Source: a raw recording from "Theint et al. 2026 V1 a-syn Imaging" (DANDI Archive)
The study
Lewy body dementias involve alpha-synuclein aggregates in cortical neurons and impaired visual perception. The authors inject primary visual cortex (V1) of Thy1-jRGECO1a mice with alpha-synuclein pre-formed fibrils, which seed aggregates, or a control solution, and image activity through a cranial window over the following months.

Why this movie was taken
It is one of many recordings made to measure spontaneous and visually evoked activity. Mouse 329, awake and head-fixed, 5 months after injection (fibrils or control not stated), upper layers of V1, 63 µm deep. Two-photon imaging of jRGECO1a, a red calcium indicator that brightens when neurons and their processes fire; it does not report aggregates. Left: fluorescence. Right: the same field as dF/F, 0% (black) to +89% (white), against each pixel's 30th percentile; faint flickering grain is photon noise. By protocol, gratings in one of 8 directions appear for 1 s with 3 s of gray between; onsets and directions are not in the file. 59.6 s excerpt, 150 frames, 0.4 s apart, each averaging 4 raw frames, so fast events are blurred. Pixels 1.1 µm. Frames rigidly aligned and smoothed; depth motion remains, bleaching uncorrected.

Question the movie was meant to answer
Which cells or processes change in fluorescence during grating presentation, when, how strongly, and how much together?

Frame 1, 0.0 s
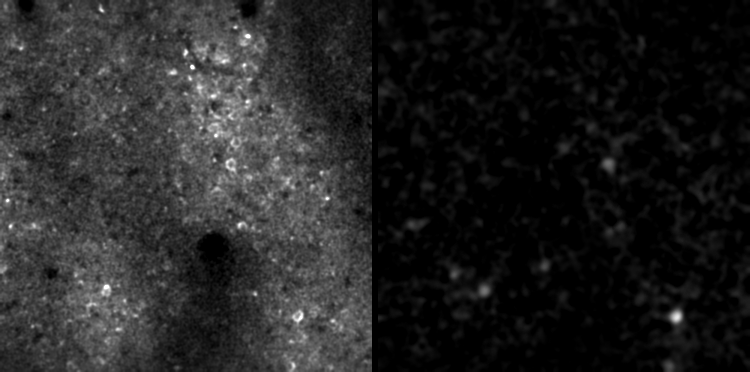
The field is a thin slice of superficial visual cortex, where pyramidal neurons send their apical dendrites up among incoming axons. Ring-shaped profiles about 10 µm across stand out from a fine, grainy neuropil; these are probably somata, with jRGECO1a in the cytoplasm around an indicator-poor nucleus. Pyramidal somata at 63 µm would be unusually shallow, since layer 2 typically begins near 120 µm in mouse V1 (PMC7092962), so the stated depth or the tissue thickness under the window may differ from normal. The small bright puncta could be dendrites or axonal swellings cut in cross-section, or jRGECO1a stored in lysosomes, where it is known to accumulate (PMC4846379). Blood vessels carry no indicator, so they appear as dark holes, and overlying ones probably cast the broad shadows where activity will be harder to detect.

When a neuron spikes, voltage-gated channels admit calcium, which jRGECO1a binds and reports as a brightening that outlasts the spikes. In healthy V1, many neurons prefer particular grating directions, so each grating should recruit a subset; the recording tests who responds, how strongly, and how much together.

At this moment the network is mostly quiet. Calcium is elevated in a sparse set of sites, strongest in one ring-shaped cell near the lower edge, with weaker signals in several others, some matching resolved cell bodies. One frame cannot separate a grating response from spontaneous firing or a small depth shift, nor show whether these cells fired together. The treatment is unknown, so sparse activity implies no pathology.

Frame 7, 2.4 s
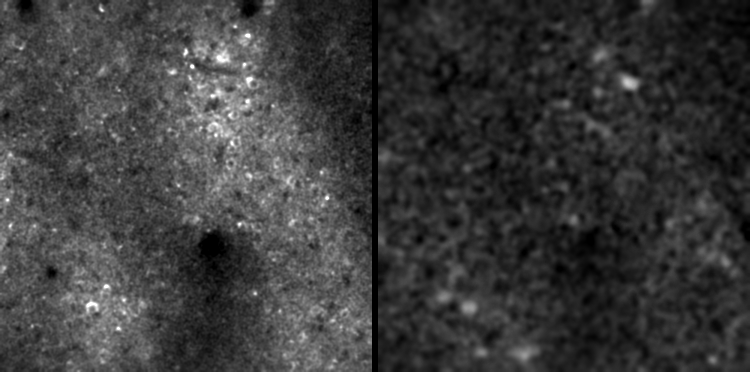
A small set of neurons is active in overlapping but staggered bouts, not as one synchronized burst. The ring-shaped cell near the lower edge, already elevated, stays bright to 1.2 s, probably through repeated spiking. A central cell and one of two neighbours at lower left peak at 0.4 s. As that neighbour dims, its partner rises and is brightest at 1.2 s, alongside two adjacent cells higher in the field. Even close neighbours thus follow different time courses, as separate tuning or inputs would produce.

By 1.6 s all these signals drop together, background included. Calcium clearance is fast enough for this: jRGECO1a signals in V1 of Thy1-jRGECO1a mice halve in roughly 110–180 ms (PMC6181368), well within one frame. The resting rings and puncta hold their outlines, so nothing requires a shift in depth. At 2.4 s one of the upper pair and the lower-left partner brighten again while the neuropil rises by about 15% across the field, as shared axonal and dendritic input could produce; a small brightness change cannot be excluded.

The roughly 1 s episode would fit a grating response, but spontaneous activity fits equally without onset times.

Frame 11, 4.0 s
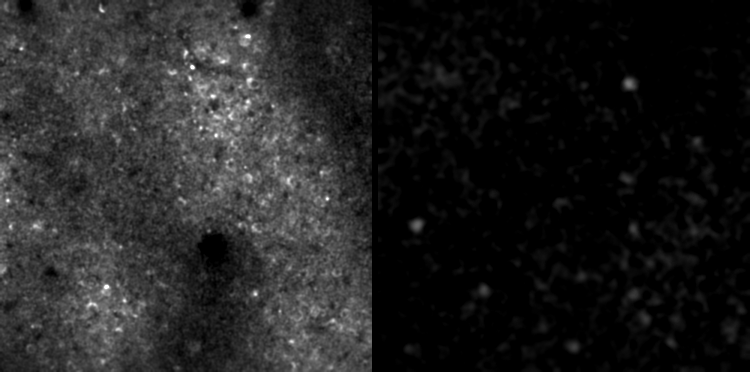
A second sparse group of neurons becomes active, peaking near 3.6 s. The cells active at 2.4 s have mostly faded by 2.8 s. A cell beneath the vessel then climbs to a peak at 3.6 s, and at 3.2 s a site above the vessel and one beside it light up. Beside it, one site gives way at 3.6 s to a ring-shaped neighbour about 15 µm away; both somata stay in view, so they are probably firing separately. At 3.6 s a left-sided cell switches on, and the upper cell and a lower-left ring seen at 2.4 s brighten again. That looks like repeated spike bouts, since extrusion lets calcium fall between them.

At 4.0 s fluorescence falls across the whole neuropil, by about 8%, while the fine structure stays as it was. Less calcium in many processes is therefore the simplest reading, though a small change in brightness would look the same. The upper and left cells remain above baseline despite this fall, which is good evidence that their calcium is raised. Grating timing remains unknown.

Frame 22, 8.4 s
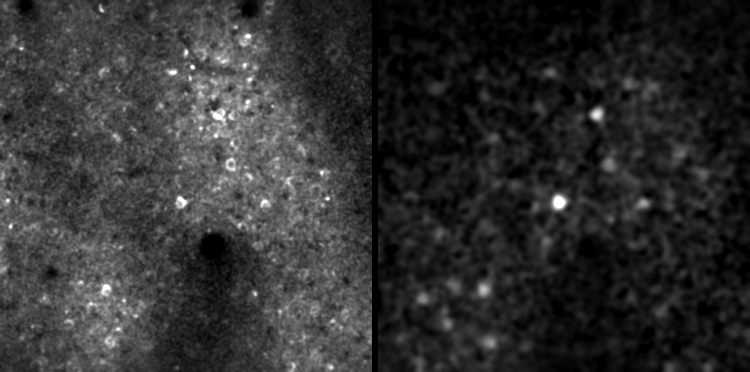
Three different small sets of neurons become active in turn, with one cell spanning much of the interval. A soma at the vessel's edge is bright by 4.8 s, stays so through 6.4 s and fades over the next second or two. That outlasts a single jRGECO1a transient, so the cell probably fires repeatedly, and its steadiness while the background changes argues against depth motion.

At 6.4 s a left-sided cell and two lower-left neighbours join it, then fall sharply by 6.8 s, consistent with a brief burst followed by calcium clearance. An oblique process several tens of micrometres long, probably a dendrite, brightens with them, but its parent soma is not identifiable.

By 8.4 s these cells are quiet and another group is active: strongly a soma above the vessel and one higher up, with weaker cells and neuropil. A lower-left ring faintly raised at 4.0 s is bright again.

The last two bouts are only 2 s apart, so grating onsets every 4 s cannot explain both; at least one is spontaneous or a late or offset response.

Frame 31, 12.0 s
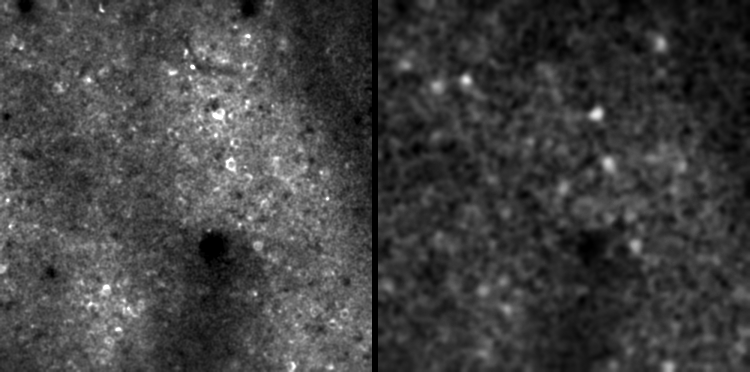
The network passes from one small group of neurons to another, with its clearest grouping at 10.0 s and a brief lull after it. The soma above the vessel stays bright to 9.2 s and is nearly gone by 9.6 s, as expected once spiking stops and calcium is extruded. The cell at the vessel's shoulder, the same soma that was active for about 3 s from 4.8 s, then rises again. At 10.0 s it peaks strongly together with a lower-left ring, a right-sided cell and an upper cell, and by 10.4 s all four have lost half their signal or more. Cells this far apart brightening in one frame would fit shared drive, visual or internal.

A cell above and beside the vessel, weakly active at 8.4 s, rises again from 10.8 to 11.2 s over a steady background, good evidence of renewed firing. An elongated site left of the vessel, perhaps a process, brightens at 11.2 s.

By 12.0 s both are gone. The cell that fired above the central rings at 8.4 s and the ring below it return with two upper-left sites, while the neuropil rises by about 17%. Shared input could produce this, since resting structure is unchanged. That cell's two brightenings are 3.6 s apart, near the 4 s grating cycle, but two events are only suggestive.

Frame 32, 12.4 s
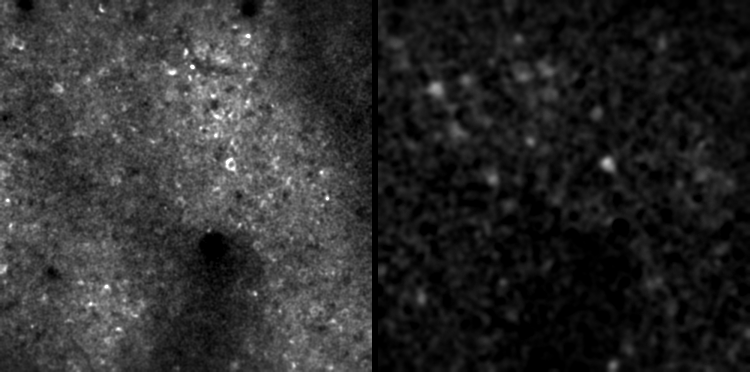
The broad activity seen at 12.0 s collapses within 0.4 s, at about the speed that calcium clearance allows. With a half-decay of 110–180 ms in these mice (PMC6181368), most of a jRGECO1a signal can be lost in one frame once spiking and input stop. The neuropil falls from about 17% to 7% above its quiet level, and stays highest at upper left. The upper cell and the ring-shaped cell beside the vessel dim with it. Rings, puncta and vessel outlines keep their places and sharpness, so the cells more probably switched off than left the imaging plane.

The ring-shaped cell below the upper cell stays bright and well formed, and one of the two upper-left sites holds its signal while its neighbour dims. These two carry raised calcium for longer, from continuing or more recent spikes. Faint rises at a few left-sided and upper sites are too weak to call firing.

So brief a neuropil event fits a short volley of shared input to many axons and dendrites. A brief change in overall brightness could add to it, and the recording cannot tell whether a grating was on screen.

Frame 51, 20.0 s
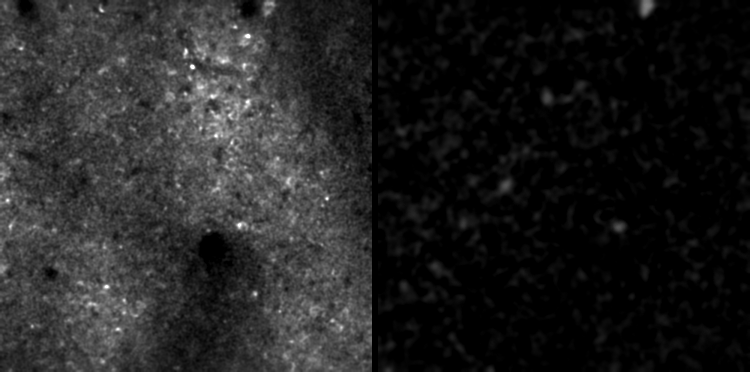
The network passes through another series of sparse, shifting bouts and ends nearly quiet. After the central ring fades, the ring-shaped cell at the vessel's shoulder climbs to a peak at 14.4 s and is still bright at 14.8 s, when a lower-left cell joins it. By 16.0 s both are dim, and two other lower-left cells and one at the top edge are strongly active. One of that pair, a ring, stays resolved before and after it brightens, so a calcium rise from spiking explains it well. It has mostly dimmed by 17.6 s, while its partner beside a small vessel stays bright, implying longer or repeated firing. The neuropil is raised by up to about 10% through the same bout.

The shoulder cell fires again from 17.6 s, peaks at 18.0 s and fades over about 2 s. Its earlier lower-left companion returns at 18.8 s, 4 s after its previous appearance and 12 s after a brightening at 6.8 s. These steps are multiples of the grating cycle, so this companion is a plausible visual responder; the shoulder cell's peaks, 3.6 s apart, fit less exactly. At 20.0 s the shoulder cell is faint, and the top-edge cell, unseen at 18.8 s, is moderately raised, perhaps by renewed firing or by motion at the field's border.

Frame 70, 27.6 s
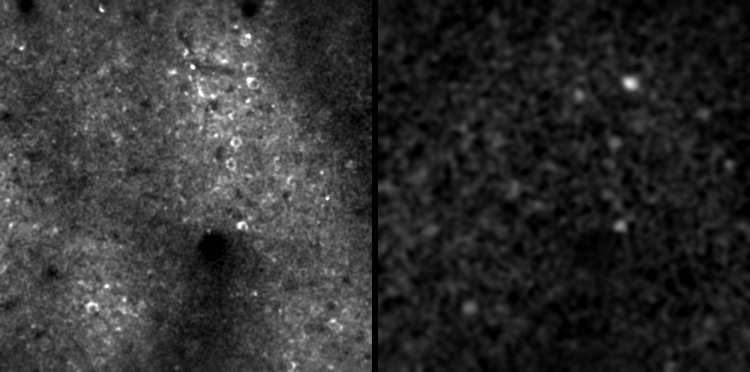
The network keeps recruiting small, changing sets of neurons rather than firing as one group. The top-edge cell brightens at 20.4 s and again to a strong peak at 21.2 s, making renewed firing more likely than border motion. Activity then ebbs over about a second, and from 22.0 to 23.6 s almost every cell and the neuropil are quiet, a true lull with the resting rings still in place.

At 24.0 s a different cell beside the vessel brightens and is mostly dim one frame later. A lower-left ring follows at 24.4 s, then the shoulder cell and a bottom-edge cell peak strongly at 24.8 s, and at 25.2 s two left-sided cells and an upper site are raised. This rapid hand-over fits separate short spike bouts. A ring-shaped cell high in the field is then strongly active at 26.4 and 27.6 s, with a partial fall between, consistent with repeated firing.

The shoulder cell is absent at 26.4 s but moderately raised at 27.6 s, 2.8 s after its previous peak, so it does not follow a strict 4 s cycle. The two central rings also brighten weakly around 27.2 to 27.6 s as the neuropil rises, which fits modest calcium entry in several cells at once.

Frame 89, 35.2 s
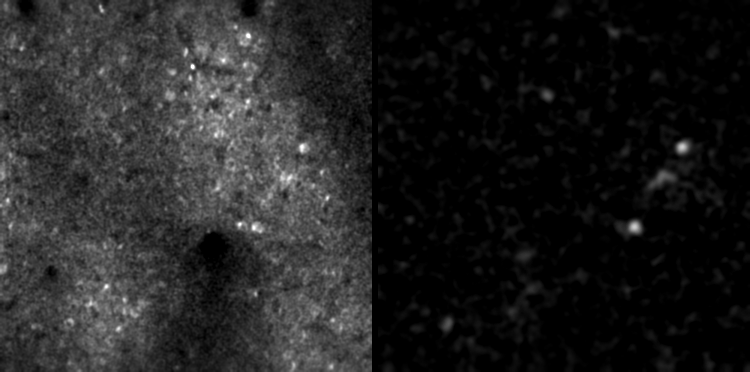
The network drops from a widespread rise into a period when mainly the shoulder cell fires, then a few different neurons become active. At 28.8 s the high ring-shaped cell has faded, an upper neighbour is raised, and neuropil brightens broadly, especially beside and above the vessel. Shared axonal input could do this. By 29.6 s a few discrete sites, including one across the vessel and a ring near the top, are bright, and almost everything is dim at 30.0 s, after a decline in steps that fits calcium clearance.

The shoulder cell fires in two bouts, strong at 30.4 s and stronger at 31.6 s after a partial fall, and is nearly quiet by 32.4 s, when the whole network is briefly silent. At 33.6 s a cell at the left border and the lower central ring peak strongly, the first lasting to 34.0 s. From 34.8 to 35.2 s a close neighbour of the shoulder cell and a right-sided cell brighten, with an elongated patch between them that is probably neurite. The neighbour is already ring-shaped at 34.8 s, so it is probably spiking; the field also shifts sideways by about half a micrometre at 35.2 s, blurring the resting rings. The neighbour was last this bright at 15.2 s, exactly five grating cycles earlier.

If the protocol was running, at least one grating began between 28.8 and 34.0 s, yet little sustained recruitment is visible.

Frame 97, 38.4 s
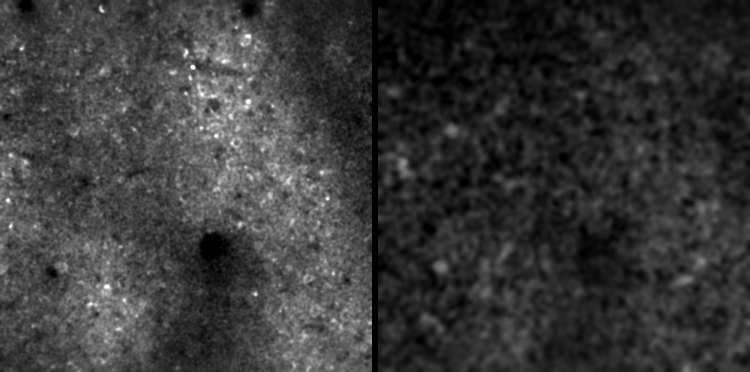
The network falls almost silent, then its neuropil brightens nearly everywhere. The right-sided cell and the elongated patch fade by 35.6 s, within the time jRGECO1a needs to lose most of its signal, while the shoulder cell brightens as its neighbour dims. The two somata are separately resolved, so they are probably firing in turn. The ring-shaped cell near the lower edge, active at the start of the recording, brightens briefly at 36.0 s. A bottom-edge cell is modestly raised from 36.4 to 37.2 s, while most other sites go quiet.

By 38.0 s a diffuse rise begins, and at 38.4 s it reaches about 13% above the quiet level. It is a little stronger on the right and below, and is proportionally as large in the shadowed tissue around the large vessel as elsewhere, so it is not stray light added to the image. Resting rings and puncta keep their places throughout. Calcium entry across many axons and dendrites is therefore plausible, perhaps from shared visual input or a change in arousal or movement, although a brief overall brightness change would scale the image in the same way. Only a few left-sided sites and a short process at lower right stand out, so widespread neuropil signal is not matched by widespread somatic firing.

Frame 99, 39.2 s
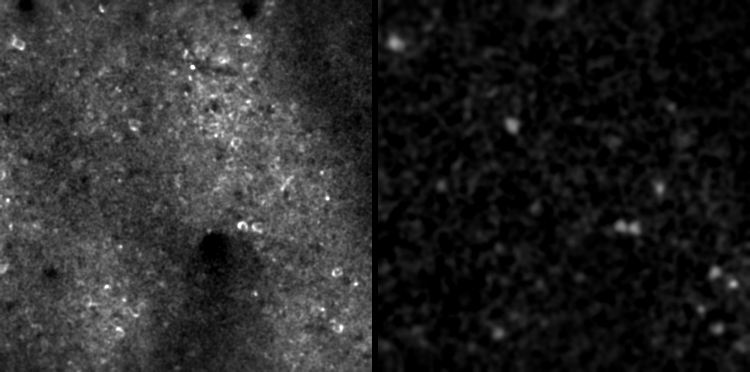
The neuropil rise subsides, then a scattered set of cells brightens together. By 38.8 s the neuropil has lost about half of its signal, and by 39.2 s most of it, a decline over two frames that fits calcium clearance; at 38.8 s only a site at the lower-right edge is weakly raised.

At 39.2 s the shoulder cell and its close neighbour form a pair of bright rings, while an upper-left cell, another nearer the centre, several right-sided sites and a short oblique process brighten too. About nine discrete sites are raised, one of the broader groupings so far. Landmark puncta, resting rings and vessel outlines do not change more than between any other two frames, so somatic calcium entry explains the grouping better than a new plane would.

The close neighbour was last bright at 35.2 s, exactly 4 s earlier, and before that at 15.2 s. That spacing matches the grating cycle, so a visual response shared by several cells is a reasonable guess for this frame. Without the onset times it stays a guess, and the shoulder cell, which fires at many other moments, is a less specific sign.

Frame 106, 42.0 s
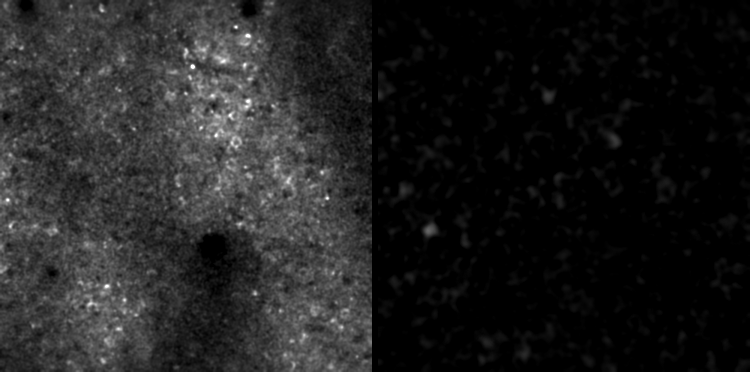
The network moves from the scattered grouping at 39.2 s through several brief sites to one strongly active neuron, then falls almost quiet. The shoulder cell stays bright at 39.6 s as its neighbour dims, and both are weak by 40.0 s, when an upper cell, a top-edge site and a right-sided cell are raised. Two other right-sided cells follow at 40.4 s, one of them staying up to 41.2 s.

At 41.2 s the upper of the two central rings brightens sharply, to the top of the scale, alongside the ring below it, other weaker neighbours and a site above the vessel. It is resolved before and after, and fades over about 0.8 s, so spiking followed by calcium clearance fits well. The neuropil, only modestly raised at about 6% through 40.0 to 41.2 s, drops below its quiet level by 41.6 s. Less input and calcium clearance could both contribute, and a small brightness change may add to them.

Somatic activity and diffuse signal thus overlap here, but this diffuse rise is much weaker than the one at 38.4 s. The two are 2.8 s apart, so they cannot both mark the same phase of a 4 s grating cycle.

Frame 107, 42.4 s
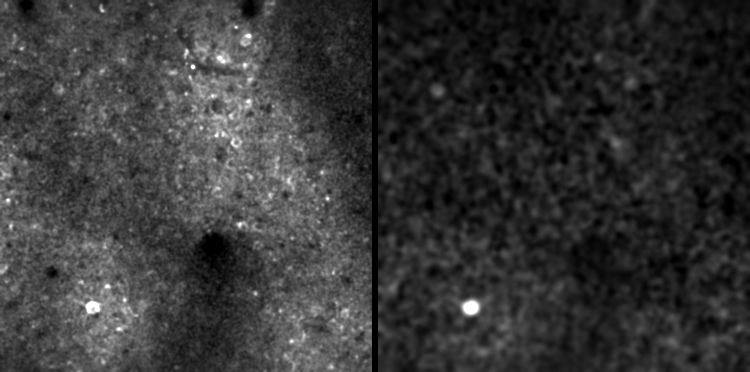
One lower-left neuron fires strongly while the neuropil brightens across the field. Its soma was a faint ring at 42.0 s and within 0.4 s becomes the brightest cell in the field, with dF/F at or beyond the top of the +89% scale. So large a rise in an already resolved cell fits a burst of spikes loading its cytoplasm with calcium. The same cell reached this level at 1.2, 6.0 and 16.8 s, so it is one of the repeatedly active neurons here.

No neighbour joins at comparable strength. A ring-shaped upper-left cell and two sites near the upper and central rings are only slightly raised. The neuropil, however, climbs from just below its quiet level to about 11% above it, most in the lower part of the field. That makes this one of the larger diffuse rises so far, as incoming axons and local dendrites firing together could produce. Resting rings and puncta keep their places, so a change of plane is not needed to explain it.

Isolated somatic firing with a broad neuropil rise could reflect one cell's grating preference within shared visual input, or spontaneous activity.

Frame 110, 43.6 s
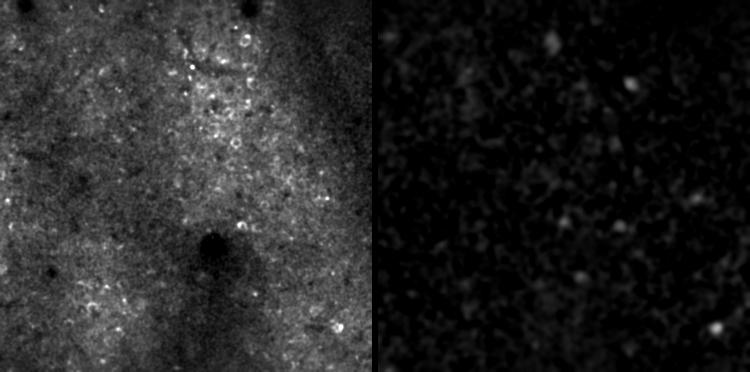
Activity passes from the strongly firing lower-left neuron to a scattered set of about ten cells, which then weakens. That neuron is still intensely bright at 42.8 s, but by 43.2 s it keeps only a modest signal, about 20% above the surrounding neuropil. With a jRGECO1a half-decay of 110–180 ms in these mice (PMC6181368), a large transient can shrink this much in 0.4 s. Its ring is still there in the same place, so the cell probably stopped spiking soon after 42.8 s.

The two sites only slightly raised at 42.4 s do strengthen: the central ring is modestly brighter at 42.8 s, while the upper site climbs to a peak at 43.2 s and then partly fades, a time course that fits a short spike bout. The shoulder cell, a site across the vessel, a lower-right ring and several other right-sided cells join strongly or moderately at 43.2 s. This is one of the broadest groupings of discrete sites so far, over a neuropil still about 8% raised, and it comes 4 s after the grouping at 39.2 s, as a grating cycle would allow.

By 43.6 s the neuropil has darkened and these sites have weakened, leaving the upper and lower-right cells clearest.

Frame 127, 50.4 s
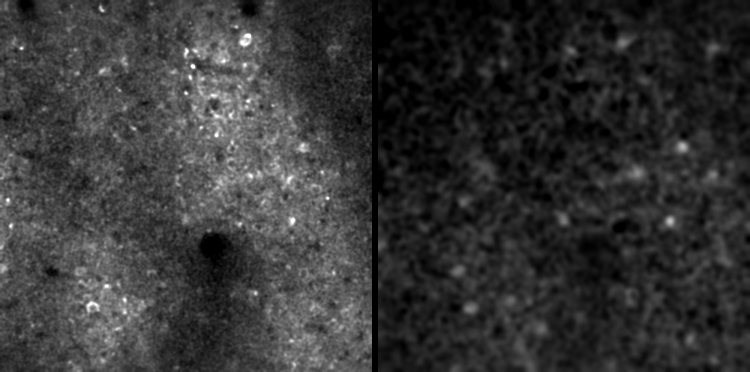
The network goes through changing small groups of active neurons to a diffuse neuropil rise. A left-sided cell and a central-right cell are strong at 44.4 s, and a top-edge cell at 45.2 s. The shoulder cell then becomes intensely bright twice, at 45.6 to 46.0 s and at 47.2 s, dimming by half in between, so it probably fires in two bursts. An upper-right cell peaks with the first burst and has faded by 46.8 s; another upper cell is moderately raised at 47.2 s, when a lower-left cell lights up. That lower-left cell also brightened at 14.8, 18.8 and 35.2 s, and all these times share nearly the same point in a 4 s cycle. By 48.0 s two upper-left sites and a close central pair are raised, then a left-sided cell at 48.4 s and a central ring at 49.2 s.

Neuropil signal, low at 48.0 to 50.0 s, is raised by about 10% almost everywhere by 50.4 s, in the shadow of the large vessel as much as elsewhere. Shared input or arousal could load many processes with calcium. Two right-sided cells also stand out. The shoulder cell looks darker than its own baseline, but it is active so often that its baseline probably includes some activity; its soma remains in place and is simply quiet.

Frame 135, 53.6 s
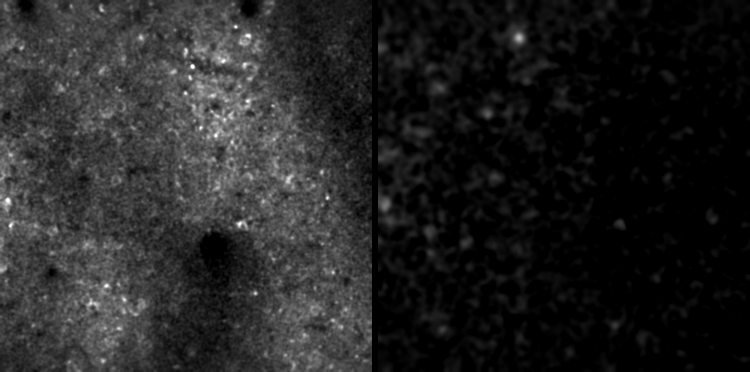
The diffuse neuropil rise that began at 50.4 s persists to 52.0 s, one of the longest so far, while short-lived groups of discrete sites come and go within it; the network then falls nearly quiet. The right-sided pair fades by 50.8 s, and a site across the vessel from the shoulder cell is bright from then to 51.6 s. At 51.2 s an upper cell and a lower-left cell reach or approach the top of the scale and the upper central ring is strong. At 51.6 s two lower-left rings, a patch below them and two upper cells are strongly raised. Sustained neuropil signal with successive somata suggests prolonged shared input, visual or from a change in state. One lower-left cell fades by 52.0 s; its close neighbour holds a moderate signal to 52.4 s even as the neuropil darkens, which fits continuing spiking better than a field-wide change.

Other sites appear for a single frame, including right-sided and lower-edge cells at 52.0 and 52.4 s, probably as brief bursts. The shoulder cell, quiet through 52.4 s, is a clear ring again at 52.8 to 53.2 s with a moderate rise, so it has resumed weak firing. At 53.6 s the neuropil falls further, most on the right, leaving one upper cell and weak left-sided sites.

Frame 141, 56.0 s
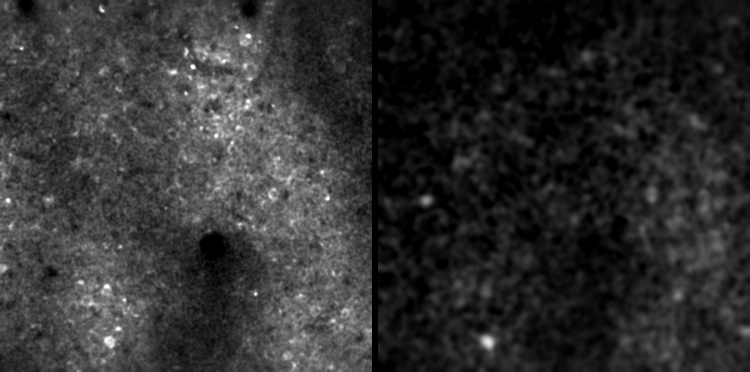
The network stays nearly silent through 54.4 s, then recruits a few neurons before its neuropil brightens. A lower-left cell rises from 54.8 s, peaks at 55.2 s and is mostly dim by 55.6 s, a graded course that fits a short spike bout followed by calcium clearance. It is the same cell that fired at 47.2 s, 8 s or two grating cycles earlier, and at 14.8 and 18.8 s, so it again keeps to one point in a 4 s cycle. That makes it the best candidate here for a grating-driven neuron. Another lower-left cell and one at the bottom edge join briefly at 55.2 s. On the left, one cell fades as its close neighbour rises from 55.6 to 56.0 s, probably through separate firing.

At 56.0 s a third lower-left cell becomes the brightest in the field, probably through strong spiking, although one frame cannot show how long it lasts. The neuropil rises within the same 0.4 s, mainly right of the vessel, where it gains nearly 20% against about 5% at upper left. So uneven a rise argues against a simple change in overall brightness, and calcium entry into many processes from local or shared input is plausible. The shoulder cell is quiet, with its soma still in place.

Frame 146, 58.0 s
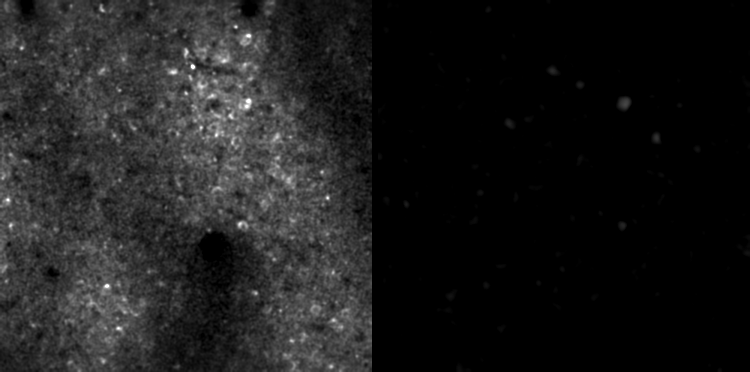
The network hands activity from the lower-left neuron to a ring-shaped upper cell, then goes almost silent. The lower-left neuron is still bright at 56.4 s but mostly dim by 56.8 s, so its bout was brief. A cell at the left border lights up to the top of the scale at 56.4 s and fades just as fast. The neuropil rise right of the vessel is largely gone at 56.4 s, a fall quick enough for calcium clearance alone, while a general rise of about 7% continues to 57.2 s.

The upper cell brightens from 56.8 s and is strongest at 57.2 to 57.6 s, in a soma resolved throughout, so repeated spiking that loads its cytoplasm with calcium fits well. A site at the vessel's edge joins at 57.2 s and another near the upper cell at 57.6 s, a staggered rather than synchronized sequence.

By 58.0 s the neuropil falls about 8% below its quiet level, the lowest so far, while the vessel and many rings stay resolved. Reduced network input may contribute, but so uniform a drop, in shadowed and bright tissue alike, probably includes a small change in brightness. The upper cell remains slightly raised despite it, probably from residual calcium.

